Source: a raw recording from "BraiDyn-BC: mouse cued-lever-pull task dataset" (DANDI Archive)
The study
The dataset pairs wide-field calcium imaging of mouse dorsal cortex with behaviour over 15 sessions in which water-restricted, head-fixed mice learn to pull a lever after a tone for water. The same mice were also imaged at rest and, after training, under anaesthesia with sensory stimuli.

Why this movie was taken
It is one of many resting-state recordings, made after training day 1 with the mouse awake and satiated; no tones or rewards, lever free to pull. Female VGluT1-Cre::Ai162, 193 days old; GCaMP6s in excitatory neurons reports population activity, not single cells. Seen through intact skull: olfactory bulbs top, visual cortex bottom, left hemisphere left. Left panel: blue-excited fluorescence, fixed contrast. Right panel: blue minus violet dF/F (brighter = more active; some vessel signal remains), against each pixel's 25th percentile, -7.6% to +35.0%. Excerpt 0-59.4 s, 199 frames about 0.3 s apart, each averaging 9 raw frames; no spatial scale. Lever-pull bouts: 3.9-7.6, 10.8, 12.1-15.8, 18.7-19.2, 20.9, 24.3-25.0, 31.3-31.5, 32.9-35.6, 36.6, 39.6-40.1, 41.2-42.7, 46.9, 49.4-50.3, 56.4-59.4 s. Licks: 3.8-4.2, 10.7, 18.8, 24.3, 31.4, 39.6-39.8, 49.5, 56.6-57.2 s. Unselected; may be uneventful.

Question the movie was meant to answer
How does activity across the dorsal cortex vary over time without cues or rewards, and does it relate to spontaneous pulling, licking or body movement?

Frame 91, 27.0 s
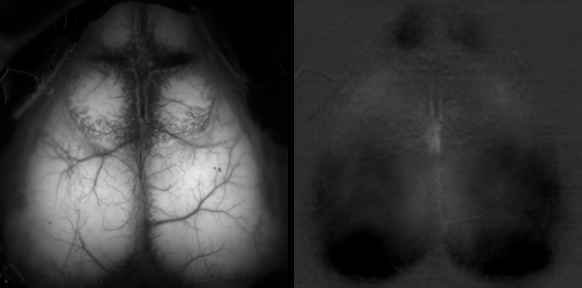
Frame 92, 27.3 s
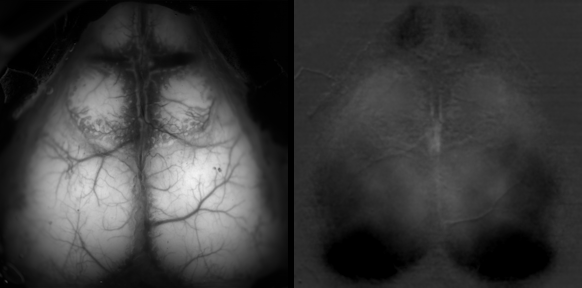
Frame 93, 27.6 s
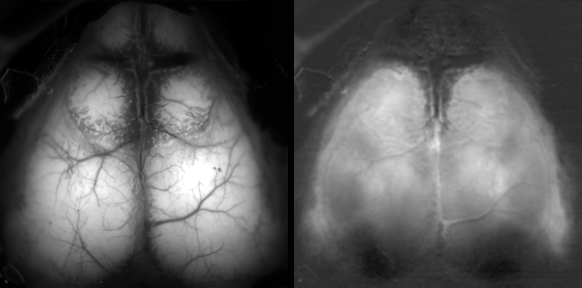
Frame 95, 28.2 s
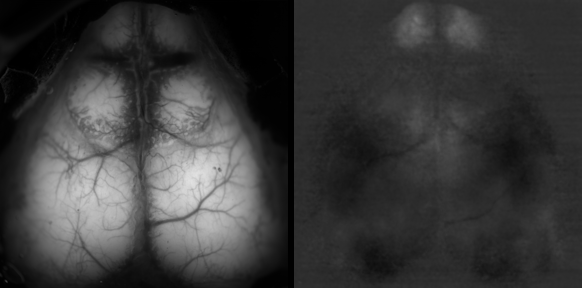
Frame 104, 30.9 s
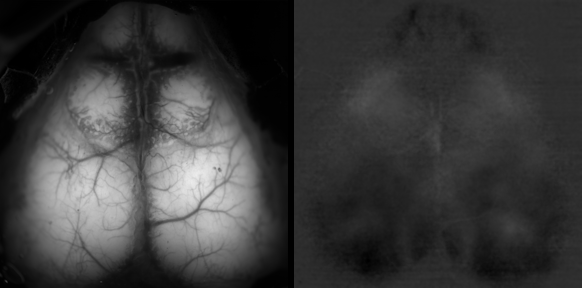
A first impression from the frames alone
Strong bilateral burst with no recorded pull or lick. Within one 0.3 s frame (27.3 to 27.6 s) frontal, limb and far lateral cortex rise together by about 15-25%, while the visual core stays below baseline and the bulbs stay near theirs. The notes give body load below its session average, and the nearest pulls are more than 2 s away. It could be an unmeasured face or tongue movement, an arousal pulse, internally generated synchrony, or an interictal-like event. Such events are described in some other GCaMP6 lines (cited in the notes), often sparing visual areas, but this line was not tested there. If abnormal, it would affect how the dataset is used.

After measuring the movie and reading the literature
A brain-wide flash without a recorded movement
A resting mouse's cortex lit up on both sides for about half a second with no lever pull or lick recorded nearby; 15 of 20 sharp flashes in this mouse began close to a pull or lick, so a small unrecorded movement is the likeliest trigger, but no video was available to test that.

The two tests that would settle the cause, video of the face and body and a field-potential recording, could not be run. What follows separates what is seen from what is inferred.

Seen. At 27.6 s much of the dorsal cortex brightened together on both sides and faded within about 0.6 s. Frontal and limb cortex rose 18-22 points in one frame and far lateral cortex 16-19; left-right map correlation was 0.91. The rise is present in uncorrected blue fluorescence (+17%), with a nearly flat reference signal, no image shift and no saturation. Averaging nine raw frames can distort its width but would not create it. Visual cortex was only relatively spared, rising about 7 points from a clipped floor. A trough, partly vascular, and a bulb rise followed.

Seen. The event is one of several. In #127, 15 of 20 sharp rises across two one-minute clips start near a pull or lick; about 5 are expected by chance. Among the 11 fast-fading rises, 6 are near a pull or lick against about 2.6 expected, a weaker, post hoc result. Size overlaps fully, and the rise map resembles 5 of 8 other bursts in the clip (r 0.66-0.84).

Seen, against. All 5 rises away from pulls and licks fade fast, while all 9 slower ones are near them. Load was below the clip median at all 5 (7 of 15 near ones). Maps vary, with correlations down to -0.64. The bulb rise is not specific. In the other two awake mice 0 of 14 sharp rises were near a pull or lick, with about one expected, so locking is shown in one mouse only. Neither of two anaesthetised clips has comparably narrow, large peaks.

Inferred. A movement- or arousal-coupled burst with an unrecorded trigger remains likeliest (about 60%). Brief whisking with whole-body twitches and later pupil dilation is documented, and the source paper says bulb activity closely matches pupil dilation in a task session. Bilateral activity without movement, also published, is the main rival (about 25%).

An interictal-like event has the most consequence. Size, symmetry and anterolateral weighting resemble flashes in other GCaMP6 lines (PMC5604087), and fast decay without recorded movement adds to that case. Against it are the locking of most of this mouse's rises, the variable maps, and the authors' statement that their animals showed no such activity, based on a supplementary figure I could not see. I give it 10%.

Limits: burst thresholds were set after seeing traces; each clip is one minute of a ten-minute (rest) recording; baseline and display floor come from the clip. What is new is a description, not a mechanism.

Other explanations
Internally generated bilateral activity or state change without movement: about 25%. For: published bilateral activity with no obvious body movement (PMC6510533); low load at 5 of 5 far rises; visual signal sank over about 25-27 s before the burst. Against: 6 of 11 fast #127 rises are near a pull or lick. Untested: video.

Interictal-like event: about 10%. For: >10% amplitude, bilateral, anterolateral weighting, weak visual involvement, 9-11 sharp rises per min in #127, and the association of fast decay with no recorded movement; all resemble PMC5604087. Against: 15 of 20 rises near movement; maps vary and some include strong visual activity; no clear separate cluster in few events (narrow prominences in #127 have a gap 5.3-8.1, then run to 31.9; a check, inconclusive); authors report no such signs. PMC5604087 found none in 7 Slc17a7-Cre;Ai95 mice but 1 of 5 Slc17a7-Cre;Camk2a-tTA;Ai93. Untested: LFP, 30 Hz widths.

Rise produced by instrument, image motion, blood flow, subtraction or averaging: <2%. It is in the uncorrected blue panel with flat reference; averaging 9 raw frames would blunt and widen a burst, not create one. These can shape the apparent width, trough depth and visual floor.

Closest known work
Nearest: PMC5604087 (opened): large, brief, bilateral, anterolateral epileptiform flashes in some GCaMP6 lines. Same: size, symmetry, weak visual involvement. Differs: Ai162 not in its tables; LFP and a distinct prominence-width cluster there, no LFP and pull/lick-locked relatives here.

PMC6510533 (opened): bilateral ongoing activity without obvious body movement. Same: symmetry, no recorded behaviour. Differs: visual task, continuous fluctuations rather than isolated bursts.

PMC13326863 (opened): brief spontaneous whisking with whole-body twitches, pupil dilation peaking about 0.54 s later. Same: plausible hidden trigger. Differs: neural data are two-photon imaging of auditory cortex.

PMC12307678 (opened): source paper.

PMC6086366 (tried, not in the open collection): the Ai162 reporter paper, which the source cites for aberrant activity; so "not tested" is verified only for PMC5604087.

Left as new: only a description of sharp bursts with no recorded pull/lick in these Ai162 rest clips (5 of 20 in #127, 14 of 14 in #52 and #116). No new mechanism is shown.

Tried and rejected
Lamp flash, saturation, image shift and blood flow as causes of the rise. Prominence-width plot for a separate cluster: inconclusive at 0.3 s sampling. Delayed bulb rise as an arousal marker: not specific. My first-draft statement that decay speed does not separate movement-free from movement-linked rises is withdrawn: individual near rises are as fast, but all 5 far rises are fast and all 9 slow rises are near (recounted). The first-draft claim about "most pulls and licks" is also withdrawn: I counted bursts near pulls, not pulls with bursts. Searches for Ai162 epileptiform reports and twitch-linked widefield bursts gave no direct match; weak evidence of absence.

